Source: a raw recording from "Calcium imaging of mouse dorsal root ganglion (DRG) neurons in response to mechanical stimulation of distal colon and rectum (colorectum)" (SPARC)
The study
The authors image whole DRGs, ex vivo and still connected to the distal colon and rectum, to characterise how colorectal sensory neurons respond to mechanical and chemical stimuli and where they lie in the ganglia.

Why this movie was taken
It is one of many recordings covering ganglia, animals and stimuli, not chosen for its content. It shows a T12 DRG from a female mouse (18.2 weeks, saline group). VGLUT2 sensory neurons express GCaMP6f (brighter when calcium rises); widefield. The stimulus, read from the file name, is fluid flow along the colorectal lining (mucosal shear; 20-30 ml/min in the record); onset times are not recorded. Only a small share of a ganglion's neurons serve the colon. Top: fluorescence, reduced in size. Bottom: the same field, aligned, showing each spot's rise over baseline relative to its surroundings (black none, white 4%), lightly smoothed in space and time; it hides field-wide changes, and focus shifts, movement or debris can light it up. Rings or crescents there when tissue shifts are probably dust. 175 frames, one in 12 of 2100, about 35 s (timed from this mouse's other recordings), so brief events can be missed. Scale not recorded.

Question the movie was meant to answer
Do any neurons in this ganglion change their calcium signal during mucosal shear, and if so where and when?

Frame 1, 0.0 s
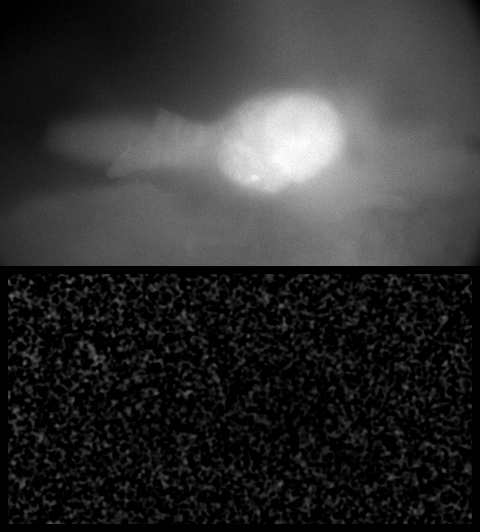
The T12 ganglion holds the cell bodies of sensory neurons, each sending one axon branch to the periphery and the other to the spinal cord; a small share reach the colon. Normally, flow that deforms the lining could open mechanically gated channels in colonic endings, or make epithelial cells release transmitters such as ATP or serotonin. Spikes then travel toward the cord and can invade the soma, where voltage-gated channels admit calcium and GCaMP6f brightens within a fraction of a second, then fades over about a second or more. The experiment asks which somata, if any, do this when fluid shears the mucosa.

At present the ganglion appears quiet. It stands out as a bright oval because VGLUT2 neurons' GCaMP6f-filled somata are packed there, while the attached trunk, probably a root or spinal nerve, is dimmer and faintly banded. A few small spots at the ganglion's lower margin are brighter than their neighbours, probably somata with more indicator, higher resting calcium or a position nearer the focal plane; brightness alone does not show firing. The change map has only fine speckle, with no soma-sized rise within the ganglion, though widefield blur could hide weak or deep responses. Whether flow has begun is unknown.

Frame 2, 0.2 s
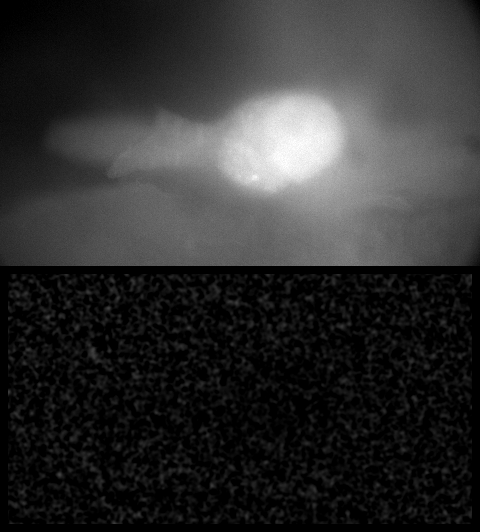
The ganglion's neurons stay quiet over this 0.2 s, with no soma-sized calcium rise inside the ganglion. GCaMP6f can brighten visibly within such an interval after a burst of spikes, so a strong response starting just now might have begun to show, though a weak or deep one could still be missed. The bright spot at the lower margin persists without a matching rise in the change map, which fits a soma with a high resting signal rather than one that has just fired.

The fine speckle rearranges and dims across the whole field, including tissue-free areas, so it is noise rather than activity. One faint patch persists, but it lies just outside the far end of the nerve trunk, where no cell bodies are expected; slight tissue movement or dust is likelier than calcium. Without a known flow onset, this quiet could be either pre-stimulus baseline or a lack of response.

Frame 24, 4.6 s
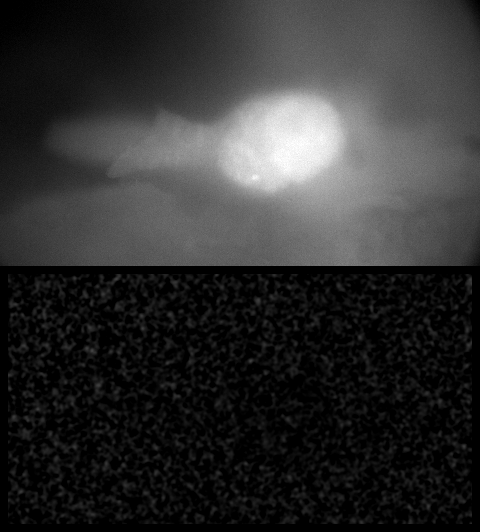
The T12 neurons remain at rest through these 4.4 s: no soma-sized calcium rise appears in the ganglion and holds its place. A soma firing a sustained train should have stayed bright, because calcium entry would keep outpacing its clearance. A lone spike in a deep or dim cell could still rise and fade within the noise.

The change map is slightly darker over the ganglion than around it, probably because bright tissue has proportionally less photon noise. A superficial response should therefore stand out well there, although out-of-focus glow from neighbouring somata would dilute a deeper one. The bright soma-like spot at the lower margin holds steady, again favouring high resting signal over firing. The faint patch off the far part of the trunk comes and goes about once a second, alternating with a point just beside it. That rhythm in tissue-free bath fits a swaying particle or fibre better than either noise or calcium. Either flow has not begun, or it has not detectably recruited these neurons.

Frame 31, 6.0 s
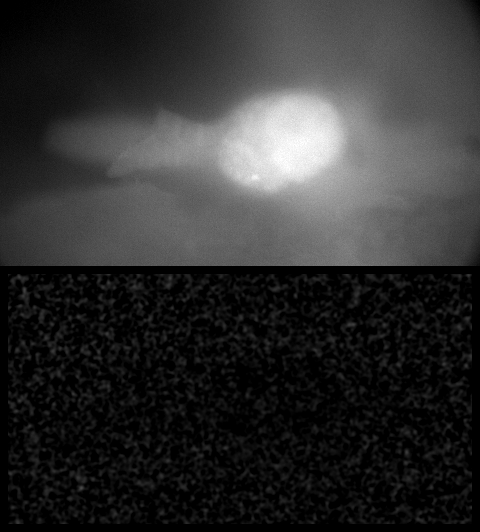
The T12 neurons stay at rest for another 1.4 s, with no soma-sized calcium rise building in the ganglion. A GCaMP6f transient in DRG somata takes one to two seconds to fade (PMC6513768), so at 0.2 s spacing a firing soma should glow at the same place in several successive frames. Here the faint specks change position each time and are no stronger over the ganglion than over tissue-free areas.

The ganglion itself begins to creep, by little more than a thousandth of its length, without any change in sharpness. Something is pulling gently on the attached tissue or its bath; gut tone or flow could do it, but neither is visible. Lone spikes, which admit little calcium, and deep cells could still go undetected. The silence fits a pre-flow baseline, or flow that has not driven these neurons to fire detectably.

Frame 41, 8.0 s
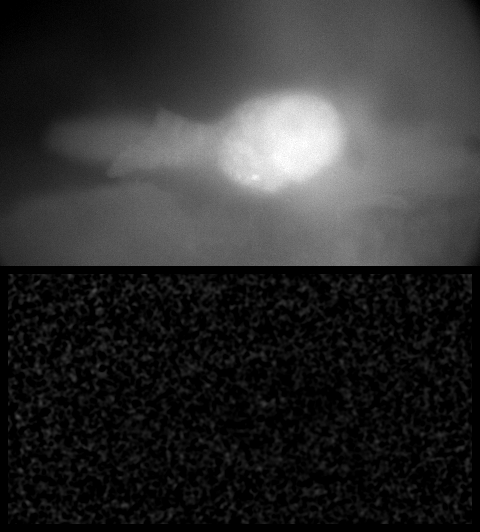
Most of the ganglion remains at rest for another 2 s, but one site in its body, just on the trunk side of centre, begins to brighten. A faint speck emerges there from about 7.2 s and strengthens to roughly 0.7% by 8.0 s, holding its place while the surrounding speckle reshuffles. This could be the first part of a weak calcium rise in one soma. Because calcium clears more slowly than it enters, a real response should persist or brighten over the next frames.

The ganglion keeps creeping, and has now moved by about three thousandths of its length since 4.6 s, with its focus unchanged. A shift of that size can light up a small contrast boundary, so movement remains a rival explanation for the speck. The bright somata at the lower margin show no matching change. Gut contraction or flow could tug on the attached ganglion, but the frames cannot show which, or whether flow has started.

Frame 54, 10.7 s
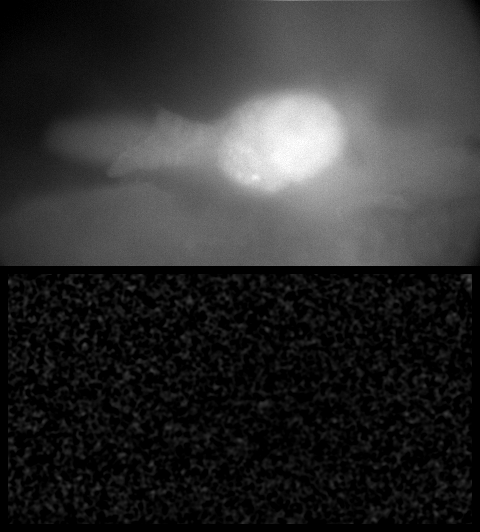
A neuron in the ganglion's body has probably raised its calcium, though weakly. At the site just on the trunk side of centre, the rise that was building by 8.0 s peaks near 1% at about 8.6 s and then sinks slowly; about 0.6% still remains at 10.7 s. It keeps its place while the surrounding speckle reshuffles, so noise is excluded.

GCaMP6f in these somata usually returns to baseline within one to two seconds of a spike (PMC6513768). A build-up of more than a second followed by this slow fall therefore fits a loose train of spikes, thinning out, better than one brief burst. The small size could reflect few spikes, or out-of-focus glow diluting a deeper cell. Movement is not ruled out, because the spot is slightly elongated and its rise follows the ganglion's creep. Yet most of that creep was over by 8 s, and the signal falls although the tissue does not move back, which favours calcium.

One event without a known flow onset could be a shear response, a reaction to gut contraction, or spontaneous firing. No other soma clearly joins in.

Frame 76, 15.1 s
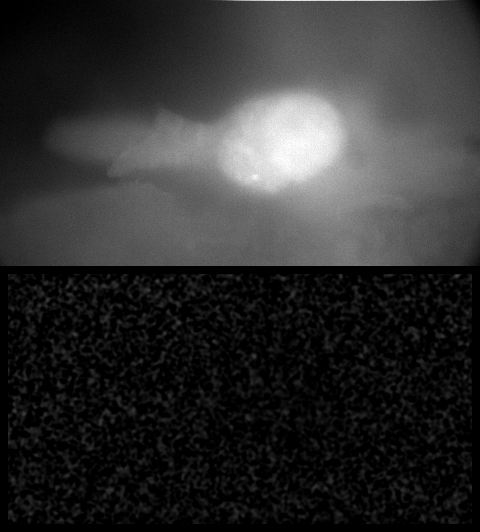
The weak calcium rise near the ganglion's centre has died away. It sinks gradually from about 0.6%, is lost in the speckle of the change map from about 12 s and has reached its earlier level by about 14 s, so the whole event lasted roughly 5 s or more. No other soma lights up and holds its place, and a repeat of similar size would have been seen.

This duration bears on the kind of ending. In mouse colon, mucosal afferents are silent at rest and answer light stroking with a brief burst, and they are rare in the splanchnic supply whose somata lie in T10 to L1 (PMC6288476). A slow rise and fall of several seconds fits such a burst poorly. A muscular or mesenteric ending pulled by a passing contraction, or spontaneous firing, would fit as well or better.

The ganglion now lies still and its sharpness is steady, so the final fade is not a visible shift of the tissue. Without the flow onset these causes cannot be separated.

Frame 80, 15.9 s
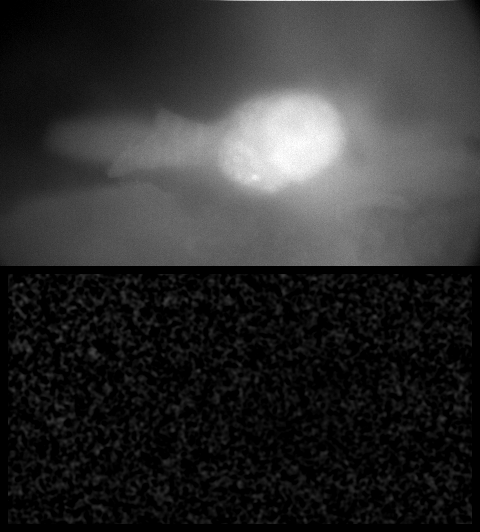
The ganglion's neurons stay at rest over this 0.8 s, and the central cell that probably raised its calcium near 8.6 s does not do so again detectably. Its site stays within the speckle in every frame, and no other soma brightens and holds its place. At 0.2 s spacing an event as large as the earlier one should have shown at least its rise, so the brief silence argues only against a repeat of that size.

A speck appears beside the nerve trunk at the end of the interval. It is not new: this point has brightened about once a second since the recording began. It lies in tissue-free bath where no sensory somata are expected, so it is probably a particle or strand swaying there rather than a cell.

The ganglion holds its position and its focus, with the small marginal somata and the trunk's banding no sharper than before. The tissue therefore gives no sign of contraction or flow starting here.

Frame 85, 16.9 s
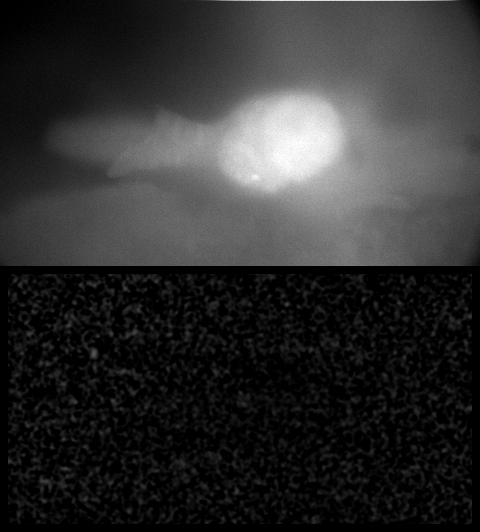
The ganglion's neurons stay at rest for another second: no soma-sized calcium rise holds its place, and the central cell shows no comparable repeat. With 0.2 s spacing, GCaMP6f's slower decay should have carried a similar event across several frames, although lone spikes or deep cells could still be missed.

The speck beside the nerve trunk fades after 16.1 s and returns at the same place at 16.9 s, while a neighbouring point brightens in between. This alternation, about one cycle per second, describes something small swinging back and forth off the trunk, where no sensory somata lie. A neuron firing rhythmically would brighten in one place without a partner taking its turn. The sway may report pulsing of the bath or its supply, but its driver is not visible.

The small soma-like points on the ganglion's lower, trunk-side margin keep the same sharpness, so the tissue is not measurably moving through focus. The quiet could still precede flow.

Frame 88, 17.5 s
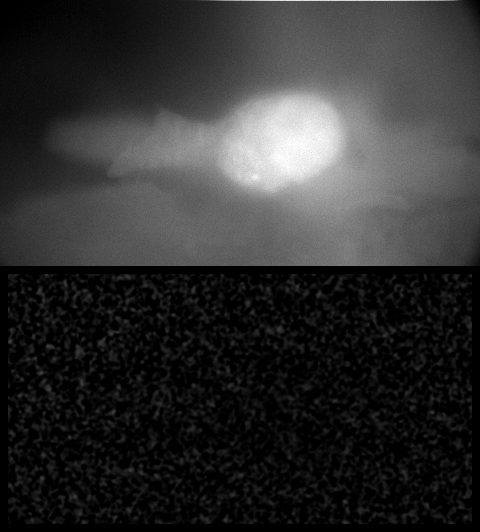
The ganglion's neurons stay at rest for another 0.6 s. No soma brightens and holds its place, and the central cell that probably raised its calcium near 8.6 s shows no repeat. GCaMP6f's slow decay should have kept a similar event visible across these 0.2 s steps, although lone spikes or deep cells could still be missed.

The speck beside the trunk is clearest at 17.1 s, faint at 17.3 s and gone by 17.5 s, another turn of its roughly one-second cycle. Its position in tissue-free bath and its regular swing argue against a sensory soma.

The trunk's banding and the small marginal somata show no change in sharpness beyond frame-to-frame noise, and the ganglion does not shift. The sway beside the trunk is therefore local and does not carry the ganglion with it enough to mimic a calcium signal. It cannot show whether flow has begun.

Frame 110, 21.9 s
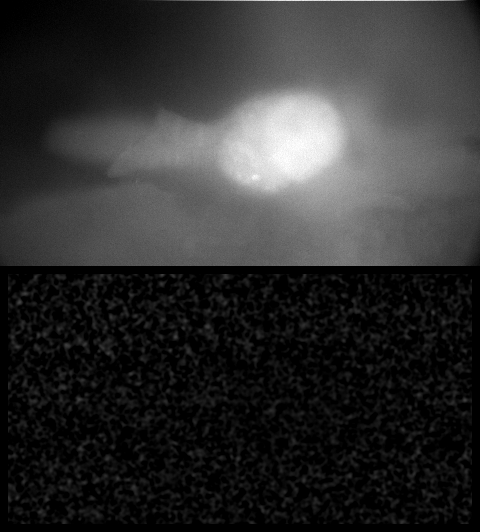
The T12 neurons remain at rest over these 4.4 s. No soma in the ganglion shows a calcium rise that clearly holds its place, and the central cell that probably raised its calcium near 8.6 s shows no repeat. A transient as long as the earlier one would have been seen, while a lone spike could have been missed.

About 8 to 10 s have now passed since that event faded. If flow was already running, the neuron was not being driven steadily; an ending that adapts, a single passing contraction or spontaneous firing would still fit, as would flow that has not yet begun.

The speck beside the trunk and its neighbour go on alternating about once a second, which favours something swaying there rather than passing dust. The ganglion itself stays still and evenly focused, so this quiet stretch is a good baseline for its neurons.

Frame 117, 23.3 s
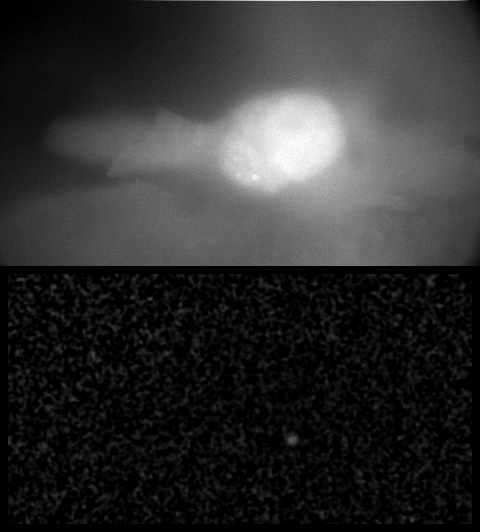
A second neuron has begun to fire, close to the ganglion's lower margin on the side of the bright resting soma away from the trunk. Its rise emerges at about 21.9 to 22.1 s, reaches about 1.3% at 22.5 s and sinks to about 0.5% by 22.9 s. It then returns at the same place at 23.1 s and climbs to nearly 2% by 23.3 s, as a compact, soma-sized spot well above its surroundings.

A small rise followed by a larger one would fit a few spikes, partial calcium clearance, then a denser burst that outpaces clearance. Although too faint to see by eye in the fluorescence image, the rise is present there when the cell is compared with its immediate surroundings. The ganglion is lying still and the nearby bright somata show no matching change, so movement does not explain it.

The site differs from that of the weak central event near 8.6 s, which stays quiet. Flow may be recruiting this cell, but contraction or spontaneous firing could do the same; sustained or repeated activity would strengthen the case for drive from the colon.

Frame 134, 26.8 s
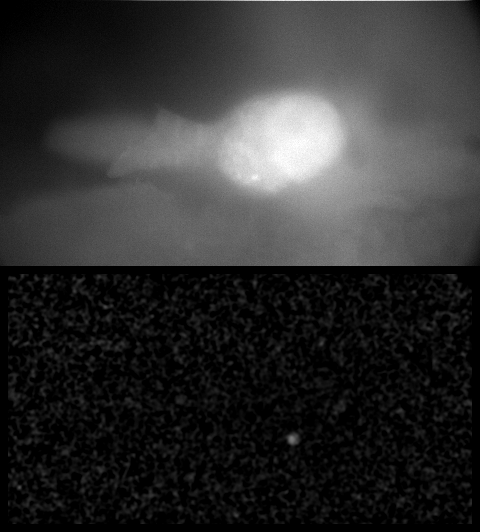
The neuron near the lower margin is now in sustained activity. Its rise reaches about 2.5% by 23.9 s, crests near 3% at about 25.6 s and then settles at a little over 2%, where it holds to 26.8 s. A single burst should have largely decayed within this time, so repeated spikes are probably readmitting calcium about as fast as pumps and buffers remove it. The plateau fits that balance, although spikes cannot be counted from it.

The spot is round, compact and fixed, and the ganglion scarcely moves, which makes calcium convincing. The central cell stays quiet. A much weaker glow, below 1%, appears from about 23.5 s on the ganglion's edge opposite the trunk. Tissue brightness falls steeply there and the glow is ragged, so a slight change at that edge is likelier than a second soma.

Maintained firing would fit a slowly adapting ending under prolonged drive. It fits a pure mucosal ending less well: these give brief bursts and are rare among mouse splanchnic afferents, whereas mesenteric endings, which respond to stretch of the mesentery, are common (PMC6288476). A prolonged contraction or ongoing spontaneous discharge could look the same without the flow onset.

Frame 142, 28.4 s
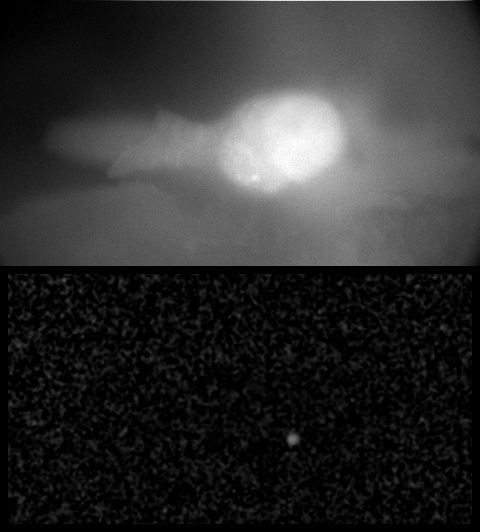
The neuron near the lower margin keeps its calcium raised for another 1.6 s, so its elevation has now lasted about 5 s. Its rise stays close to two percent in every frame, so the slight easing suggested at 26.8 s has not become a clear decay. At roughly 0.2 s spacing, separate bursts with long gaps should have made the signal sag and recover. The steadiness instead favours fairly regular, closely spaced spikes, although GCaMP6f's slow decay and the map's smoothing would merge individual ones.

Another possibility is that firing has already slowed or stopped. In DRG neurons studied elsewhere, mitochondria take up a large calcium load and release it slowly, holding a plateau after the spikes end. The small percentage does not exclude a large load, because out-of-focus glow dilutes it.

The first neuron remains quiet and no other soma joins, so the activity still involves only one detectable cell. A prompt fall when flow stops would support drive from the colon, but that time is unknown.

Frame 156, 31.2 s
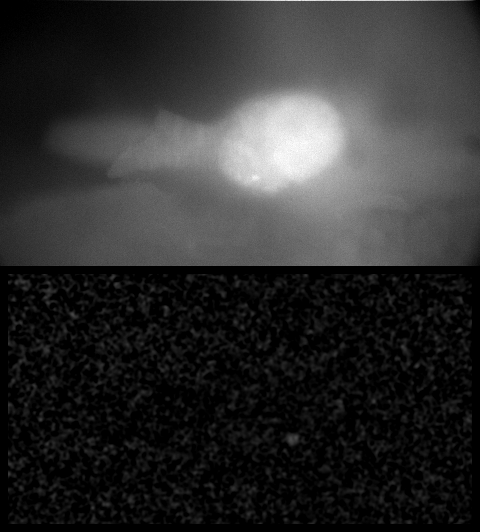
The neuron near the lower margin is now losing calcium, probably because its firing is slowing or has stopped. Its rise stays close to the plateau until about 30 s, then falls to about 1.4% by 31.2 s, still well above the speckle at the same site.

Calcium removal by pumps and exchangers now outpaces entry. The fall is gradual, so spikes may be thinning out as the ending adapts or its drive wanes, or firing may have stopped with calcium now simply clearing. Slow calcium release from mitochondria would also fit, and GCaMP6f cannot separate these here.

From about 30.2 s the whole field dims, by about 1.5% over the ganglion and 3% around it, including tissue-free areas. That is a change in light or bath, not calcium. The cell's fall is measured against its own neighbours and so is not produced by this dimming, and the tissue stays in focus. The two nearly coincide, however, so a change in the bath or flow at this moment is possible, though nothing here identifies it.

At about 8 s so far, this activity is both stronger and longer than the central event. Flow ending, adaptation during flow, or the end of a contraction could each explain the decline.

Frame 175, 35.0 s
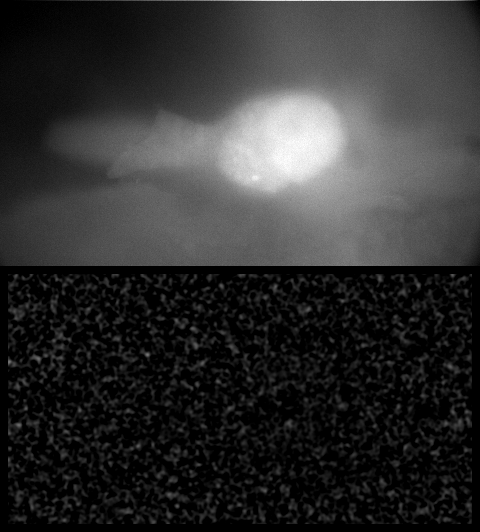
The neuron near the lower margin has returned to rest. Its rise, 1.4% at 31.2 s, falls smoothly to about 0.6% at 32.5 s and is within noise by about 34.5 s. From 29.8 s onward the fall follows a single decay with a time constant near 2 s, not much slower than usual GCaMP6f recovery in these somata (PMC6513768). Firing therefore probably ended, or nearly so, around 30 s, and calcium then cleared passively, so there is no sign of a lingering mitochondrial tail.

A third neuron has probably begun to fire just inside the ganglion's trunk-side edge. A compact rise emerges at about 33.0 s, climbs to about 2% by 34 s and is falling by 34.8 s. Speckle strengthens everywhere in the last frame, so the end of this event is not captured. The ganglion shifts very little here and had shifted more just before without lighting this spot, so calcium is likelier than edge movement.

Overall, one neuron was convincingly active and two more were probably active, the central one least surely, at separate sites and times. Without the flow onset, none can be assigned to mucosal shear.

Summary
Sensory neurons of the T12 ganglion carry signals from the periphery to the spinal cord. When spikes invade a soma, calcium enters through voltage-gated channels and brightens GCaMP6f; clearance then dims it. In this movie most of the ganglion stayed detectably quiet, and activity was sparse. A site near the centre rose weakly from about 7 s, peaked near 1% at 8.6 s and faded by about 12 to 14 s. After a quiet stretch, a neuron at the lower margin rose to about 1.3% at 22.5 s, dipped by 22.9 s, then climbed to a crest near 3% at 25.6 s. It held a little over 2% until about 30 s and decayed with a time constant near 2 s, reaching noise by about 34.5 s. Repeated spiking that stopped near 30 s is the likeliest cause. A third site, just inside the trunk-side edge, rose from 33.0 s to about 2% and was falling as the movie ended.

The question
The movie answers partly. At least one neuron changed its calcium signal: the lower-margin cell, from about 22 to 33 s. The 23.3 s frame shows its compact, soma-sized rise, absent at 0.0, 8.0 and 16.9 s and no longer distinguishable at 35.0 s. The trunk-side edge cell (33.0 s to the end) is probable. The central site is the weakest case: it is elongated, its rise follows a slight creep of the ganglion, and in a probable distension recording of the same field it brightened again while the tissue shifted. The other two sites stayed flat in that recording. Whether shear caused any of this cannot be told, because flow onset and offset are unknown and no response repeats. Contraction or spontaneous firing would fit too. Weak, deep or brief responses, and any calcium change shared across the field, could have been missed.

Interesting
1. The marginal neuron's calcium dipped after a first small rise, then climbed to a plateau of several seconds. A few spikes may have preceded a sustained train. The sequence is well above noise; its cause is less sure. Recording spikes from its axon during imaging, with timed flow, would test this.

2. Its firing outlasted what mucosal endings usually do. In mice these give brief bursts to stroking and are rare in the splanchnic supply served by T10 to L1, where mesenteric endings are common (PMC6288476). It may be a stretch-sensitive ending pulled by flow or contraction, although it was silent during the probable distension. Confidence is low. Repeated timed shear, stretch and probing, with retrograde tracing from the colon, would separate these.

3. The whole field dimmed by about 1.5 to 3% from 30.2 s, tissue-free areas included, close to when the marginal cell's calcium began to fall. The dimming is certain and is not calcium; a link to flow stopping is a guess. The ganglion also crept by less than a hundredth of its length at 4.6 to 8 s and 26.6 to 32 s, without losing focus. Logging pump and pressure beside the images, and filming the colon, would show whether flow or contraction lies behind these changes.

